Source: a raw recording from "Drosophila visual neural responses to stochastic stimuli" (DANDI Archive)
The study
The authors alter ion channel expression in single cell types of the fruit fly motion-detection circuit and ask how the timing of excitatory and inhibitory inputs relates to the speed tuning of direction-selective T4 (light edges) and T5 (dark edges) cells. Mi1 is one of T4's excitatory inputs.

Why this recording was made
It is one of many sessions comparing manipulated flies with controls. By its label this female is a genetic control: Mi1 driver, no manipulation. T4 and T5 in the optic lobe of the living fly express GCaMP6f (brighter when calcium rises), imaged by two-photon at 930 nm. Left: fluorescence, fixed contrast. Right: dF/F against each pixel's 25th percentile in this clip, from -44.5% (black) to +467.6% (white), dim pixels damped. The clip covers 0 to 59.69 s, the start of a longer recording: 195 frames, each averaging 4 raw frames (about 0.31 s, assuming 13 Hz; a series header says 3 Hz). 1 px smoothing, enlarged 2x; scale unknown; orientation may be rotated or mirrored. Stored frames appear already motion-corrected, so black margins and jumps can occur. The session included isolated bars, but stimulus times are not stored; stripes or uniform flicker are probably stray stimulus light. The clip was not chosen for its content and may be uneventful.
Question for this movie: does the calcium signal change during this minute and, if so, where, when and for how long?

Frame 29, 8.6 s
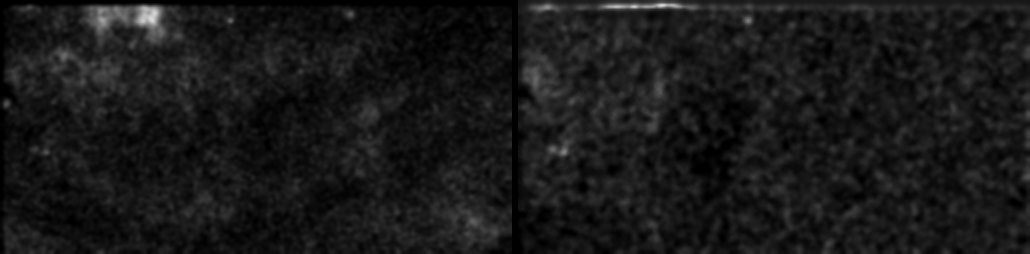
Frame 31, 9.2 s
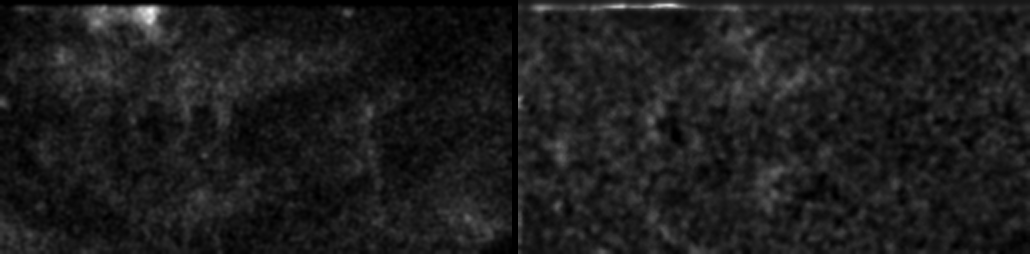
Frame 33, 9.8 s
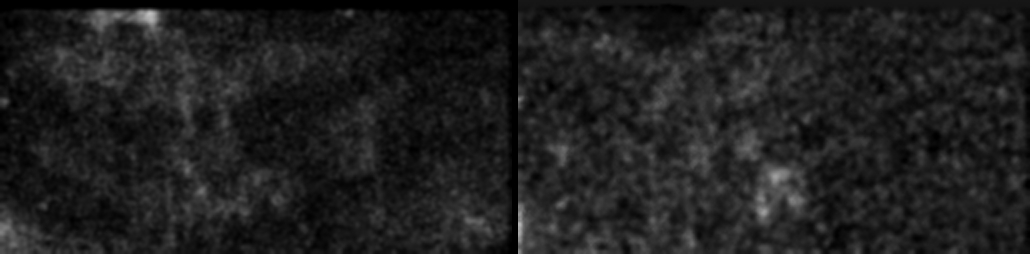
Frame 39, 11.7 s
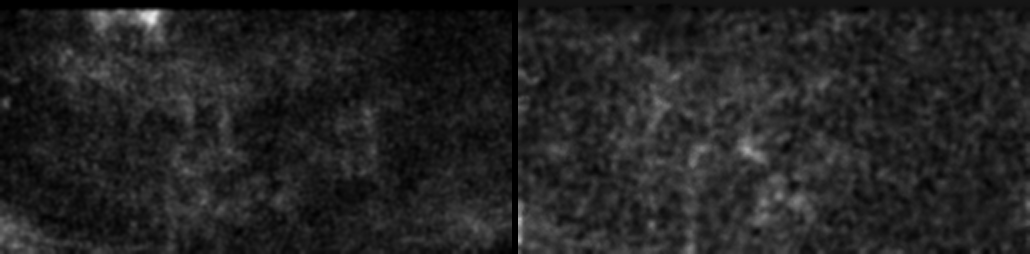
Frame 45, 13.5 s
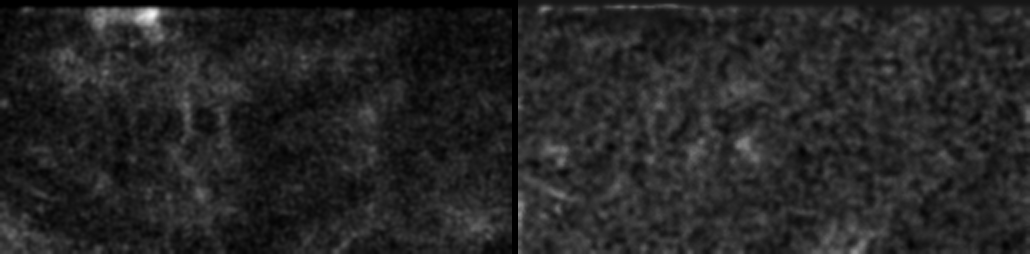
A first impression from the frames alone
One lateral T4/T5 site stays raised through whole bright phases and switches off in quiet phases, with a recurring branched outline. Seen: a spot- or T/Y-shaped profile is raised from about 8.6 to 22-23 s, from about 33 to 52 s, and again from 57.5 s. It is absent at 0-7.7, 24.6-32.3 and 52-57 s. Similar branched outlines return in different cycles (9.8, 13.5, 40.9, 49.2, 59.7 s), which suggests one structure. The second episode is longer at both ends: it starts before the outward sweep reaches the lateral side and outlasts that sweep by several seconds, so local edge passage alone does not set its timing. Known: T4/T5 respond mainly to moving edges, and GCaMP6f decays within about a second. Inference: the site follows a light state, for example tonic disinhibition of T4 when an OFF-responding inhibitory input such as Mi9 falls silent in the light, or it belongs to an off-target cell with sustained responses. The main rival is a slow focus shift locked to the stimulus.

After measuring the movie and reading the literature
One small brain spot stays lit, then off
In one fruit fly, a small branched spot in the motion-vision area stayed bright for about 15 seconds in each of two complete cycles and vanished in between, apparently following screen brightness, but the cell is unidentified and five other recordings showed no such spot.

What is missing comes first. There is no stimulus log, calcium-insensitive marker or cell label, and the source paper could not be opened. Cause and cell type are therefore untested.

What is seen: in one of six flies, one branched patch of about 140 native pixels is raised in three of three bright phases, two of them complete, and absent in three of three quiet phases. Raw fluorescence goes from 86-106 to 214-231, and contrast over the surround from about zero to +68 to +111. Masks made from either cycle alone find a single island at the same place and predict the other cycle. The first reader's times hold, but at half-height the episodes are similar, 15.4 and 16.3 s; the second mostly has a slower tail.

Could processing make it? Not the ratio display, because the raw panel shows it. Four-frame averaging hides faster structure, so fused brief responses remain possible. The one-minute excerpt limits this to barely 2.4 cycles. Registration is the real concern, since crop margins move during the light cycle. Matched for margin, the site is still 77-92 in bright and -13 to -2 in quiet, and the second fall comes after the margin jump. Against me: the first quiet phase matches later structure less well, and one nearby spot dims in two of three quiet phases. I keep about 10% for a local focus shift.

The phases are probably screen brightness: dark tissue ramps up and down, and a second fly of this genotype shows the same course at zero lag, r=0.93. Yet that second fly has no such site: 0 of 7 candidates rise above their rings. No equivalent appears in any of the five other movies, although one is untestable and three seem to have other timing. Two further facts weaken a private light switch: surrounding neuropil is also raised (ring R2 0.85), and the second switch-off lags the local dark-transition transient by over 4 s.

The nearest paper opened is PMC13211874: Mi1, C2 and C3 have such light plateaus, while control T4 and T5 hardly respond to flashes. PMC8891015 makes disinhibition of T4 by Mi9 silence plausible, but in voltage. An off-target or atypical sustained cell is the cheaper reading, by inference; I did not check the driver's expression. What is new is one unidentified site with a plateau of about 15 s. The decisive test is averaging it over the whole recording against the stimulus log, with a red marker.

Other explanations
(1) Stray light alone, about 2%: accounts for about 25-35 of the site's 127-unit rise, and has no branched shape.
(2) Focus shift, about 10%. Against: at every crop margin that occurs in both states (0-4 px) the site's contrast is 77-92 in bright (n=88 frames) and -13 to -2 in quiet (n=57); at the second offset the margin jumps at 46.8-47.1 s while contrast is still 83-94 at 48.0-48.6 s; onsets at 32.9 and 57.5 s have no large jump. Shifts and margins explain 28% in-sample. Structure correlation between bright and quiet (after 8 s) is 0.87-0.92 right and 0.77-0.85 left, within bright 0.90-0.94 and 0.80-0.92. For: the first quiet epoch matches less well (left 0.51-0.65), with an x drift of up to 1.75 px; a spot 28 px from the site is weaker in two quiet phases (57, 36) than in bright ones (72-94), although it is 87 in the first quiet phase and 37 in the last bright one. Two other landmarks do not follow the state. No z marker.
(3) Repeated local motion responses during the bright phase, about 10%: no discrete peaks at 0.31 s, but the stimulus is unknown.
(4) Neuropil spillover: insufficient, since the site exceeds its ring by 68-111.
(5) dF/F display artefact: excluded, the effect is in the raw panel.

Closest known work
Nearest opened: PMC13211874. Same: GCaMP6f, full-field light gives a transient then sustained plateau in Mi1, C2 and C3, back to baseline at light offset. Differs: 5 s flashes, identified cells, and control T4 and T5 hardly responded to flashes, which counts against an ordinary T4. Left as new: one unidentified site, in a T4/T5-labelled fly, lasting about 15 s.
PMC8891015 (opened): Mi9 active in darkness and silent in light; glutamate holds T4 down. Same proposed mechanism; voltage, with no sustained T4 calcium plateau in the passages read.
PMC12672718 (opened): L3, Mi4, Mi9, Tm9 sustained; Mi1, Tm3 transient (model and cited data).
PMC8371135 (opened): Tm9 sustained to OFF, opposite sign.
PMC6917495 (abstract only): persistent hyperpolarisation in T5. Only passages around search words were read in each.

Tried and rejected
Regression of the site on shifts and margins (R2 0.28), dim right background (0.34), ring (0.85). Within-phase placebo windows: no islands in any movie. rec_15982965: ten islands before registration; the first re-check cropped the field and missed the strongest; repeated on a larger field, 7 islands remain as ratios (max 0.50-3.11), but all have darker-than-ring contrast that changes by at most about 10 units, so they reflect a low baseline plus added light. Persistence: the site keeps 76-77% of its light-corrected rise in both cycles; stalks and top-left neuropil keep 17-61% in cycle 1 but 54-90% in cycle 2, so persistence alone does not set the site apart. Last search refused.

